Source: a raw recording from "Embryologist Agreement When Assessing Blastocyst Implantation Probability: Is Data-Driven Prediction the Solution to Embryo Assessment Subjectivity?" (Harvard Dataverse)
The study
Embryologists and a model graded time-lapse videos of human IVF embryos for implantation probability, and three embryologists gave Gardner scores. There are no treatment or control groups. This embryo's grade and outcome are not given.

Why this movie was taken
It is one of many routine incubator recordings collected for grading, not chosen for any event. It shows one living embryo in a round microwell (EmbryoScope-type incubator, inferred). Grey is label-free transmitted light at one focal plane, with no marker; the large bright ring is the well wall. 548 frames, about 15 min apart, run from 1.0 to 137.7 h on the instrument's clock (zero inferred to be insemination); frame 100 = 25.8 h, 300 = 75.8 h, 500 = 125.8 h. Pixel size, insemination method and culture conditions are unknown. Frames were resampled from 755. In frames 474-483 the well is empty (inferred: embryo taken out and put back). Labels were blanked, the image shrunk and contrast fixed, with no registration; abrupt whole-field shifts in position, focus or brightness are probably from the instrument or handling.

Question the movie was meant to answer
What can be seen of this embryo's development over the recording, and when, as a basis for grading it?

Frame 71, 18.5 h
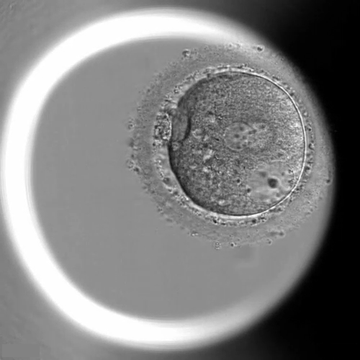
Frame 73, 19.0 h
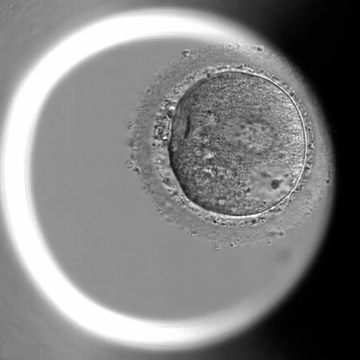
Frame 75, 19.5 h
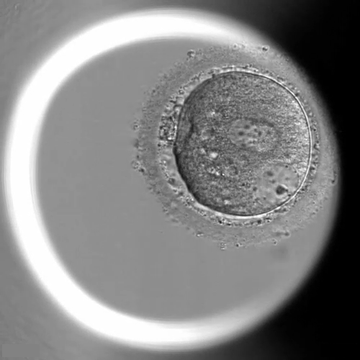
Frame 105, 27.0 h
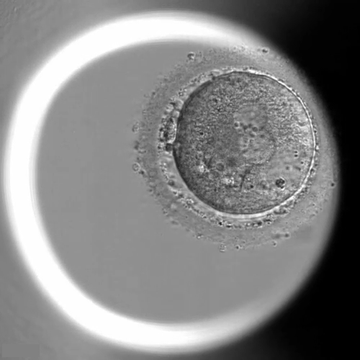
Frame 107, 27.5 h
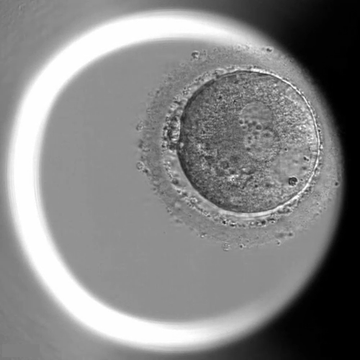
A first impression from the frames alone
Smooth organelle-poor zone lasts from the unfertilised-looking egg to at least the third cleavage round. Seen: a round granule-poor zone almost a third of the egg's width is present at 4.7 h, before any pronucleus. It moves to the cortex by 8.7 h, is still round beside the faded pronuclei at 32.0 h, and passes into one blastomere. A similar pale area with an inclusion on its rim is seen at 67.2 h, and a pale patch in an upper cell at 71.0 h may be the same. Established: smooth reticulum aggregates are reported to disappear after fertilisation, so this would be unusually long-lived. Inference: it could be a persistent reticulum aggregate, a non-membrane cytoplasmic domain that excludes organelles, or a stable vacuole. Whole inheritance by one cell would make the first two blastomeres unequal in content. Identity after 50 h is less certain because cells overlap.

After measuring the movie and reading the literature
Clear zone in egg lasts through first cleavage
In one of four human embryos viewed, a round granule-free zone nearly a third as wide as the egg appears before any nuclei form, outlasts both pronuclei and is last clearly seen in one cell after the first division; whether it is the pale zone seen at 64-69 hours, and what it is made of, is untested.

Three tests this claim needs could not be run: focal stacks to follow the zone after cleavage, dyes to identify it, and the other 139 recordings to say how often it occurs. What follows concerns one embryo; none of three others showed a similar zone.

The egg carries a large, smooth, round zone from frame 3, about 43 px across in an egg of about 144 px, with a compact clump on or inside it. It reaches the lower-right cortex by about frame 24. The first pronucleus is seen about frame 39; zone and two pronuclei are visible together at frame 117. After both pronuclei fade, the zone remains in 8 of 8 viewed frames, 125-134. It is therefore very unlikely to be a nucleus. After cleavage, a pale area by the clump is seen in the right-hand, later upper, cell in 5 of 5 frames, 138-142.

Texture agrees only moderately. The zone was 0.41-0.82 of control discs in 18 of 21 frames and lowest of all in 9, but was outside the lowest 5% in 9, and three frames showed no contrast. Equally smooth random discs exist in every egg, the pronucleus control was weak, and the blind tracker failed. Outline and continuity by eye are the main evidence. This is a single plane, not a projection. Compression and resizing can smooth granules, but would not make an outlined object that travels with a clump. Resampling can repeat frames (191/192 and 193/194 look identical), so frame counts are not independent samples.

The longer claim is not confirmed. For about 28 h, frames 143-255, no clear zone is visible, and a similar clump sits in mostly granular cytoplasm. A pale zone beside the clump at 256-258 and an oval at 266-274 may be the same structure, a nucleus or a vacuole. Texture near the clump is lower then, but ranges overlap and the surroundings grow rougher. Whole inheritance by one cell has evidence against it: the oval is smaller at 136-138 and the left cell has pale patches.

Composition is untested. A reticulum-type aggregate fits the faint, rimless look, but described discs are about 10-18 um against about 33-36 um here if egg size is usual (assumed). A low-contrast vacuole is nearly as likely. The nearest opened paper, PMC8117493, says aggregates disappear before pronuclei yet may be present in embryos. What is left as new is one timed example lasting to 36 h. The record does not mention it; the source paper was not readable. Searches found no time-lapse account of such a zone followed through first cleavage.

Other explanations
1. Low-contrast fluid vacuole with debris, about 40%. For: large, round, sharp outline, long life, dots that change position, clump apparently inside at frames 35-43, brighter than its ring by 5% or more in 8 of 21 frames. Against: lacks the strong bright/dark rim usual for vacuoles (established knowledge); zone/ring brightness is only 0.97-1.15. Papers separate the two by fluid and a bounding membrane, untestable here.
2. Extra pronucleus or retained germinal vesicle, about 5%. Against: present from frame 3, two other pronuclei seen, persists after their breakdown in 8 of 8 viewed frames.
3. Focus, compression or resampling artefact, <3% for frames 3-142. Against: an outlined object moves with the clump through many focus states.
4. Late ovals (256-289) are interphase nuclei or new vacuoles, about 60%. For: the 143-255 gap, clump in granular cytoplasm, similar round pale areas in other cells at 278-296. Against: pale zone beside the clump while the cell rounds at 256-258.
5. The zone splits or disperses at first division. For: smaller oval at 136-138, pale patch in the left cell at 137. Not excluded.

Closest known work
Nearest: PMC8117493 (opened in passages): says aggregates may be normal in MII oocytes and disappear before pronuclear formation, and may also be present in embryos. Same: clear zone in the egg. Left as new: one timed example in which such a zone outlasts pronuclei and first division; since presence in embryos is already stated, this is a modest addition.
PMC8695965 (passages): round, flat, clear discs about 10-18 um; differs in size, no time-course in the passages read.
PMC9450478, PMC11112545, PMC11471620 (passages): large aggregates resemble vacuoles but lack fluid and a membrane; no fate by time-lapse in the passages read.
PMC10037775 (passages): ploidy of embryos from such oocytes; no fate.
PMC9627164 (passages): vacuoles occur from oocyte to blastocyst stages and serve as a cell label in time-lapse; not traced from the egg in the passages read.
PMC6955588 (passages): refractile bodies plausibly match the clump; no clear zone in the passages read.
PMC5691257 (opened): asks whether a pronucleus could persist and pass to one cell; this zone predates pronuclei.
A macrovacuole case report (Wallbutton and Kasraie 2010, cited) was not read.

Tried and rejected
Blind minimum-texture tracking: jumped between egg edge, pronuclei and zone, discarded as a test. Pooling texture with other eggs: weakly specific. Nuclear explanation: rejected for the zygote by timing. Continuous lineage to frame 281: not accepted, gap at 143-255. Late texture fall as proof of return: not accepted, ranges overlap and surrounding texture rises. Whole inheritance by one cell: not accepted. Attempt to open a macrovacuole case report by a remembered id returned an unrelated paper.

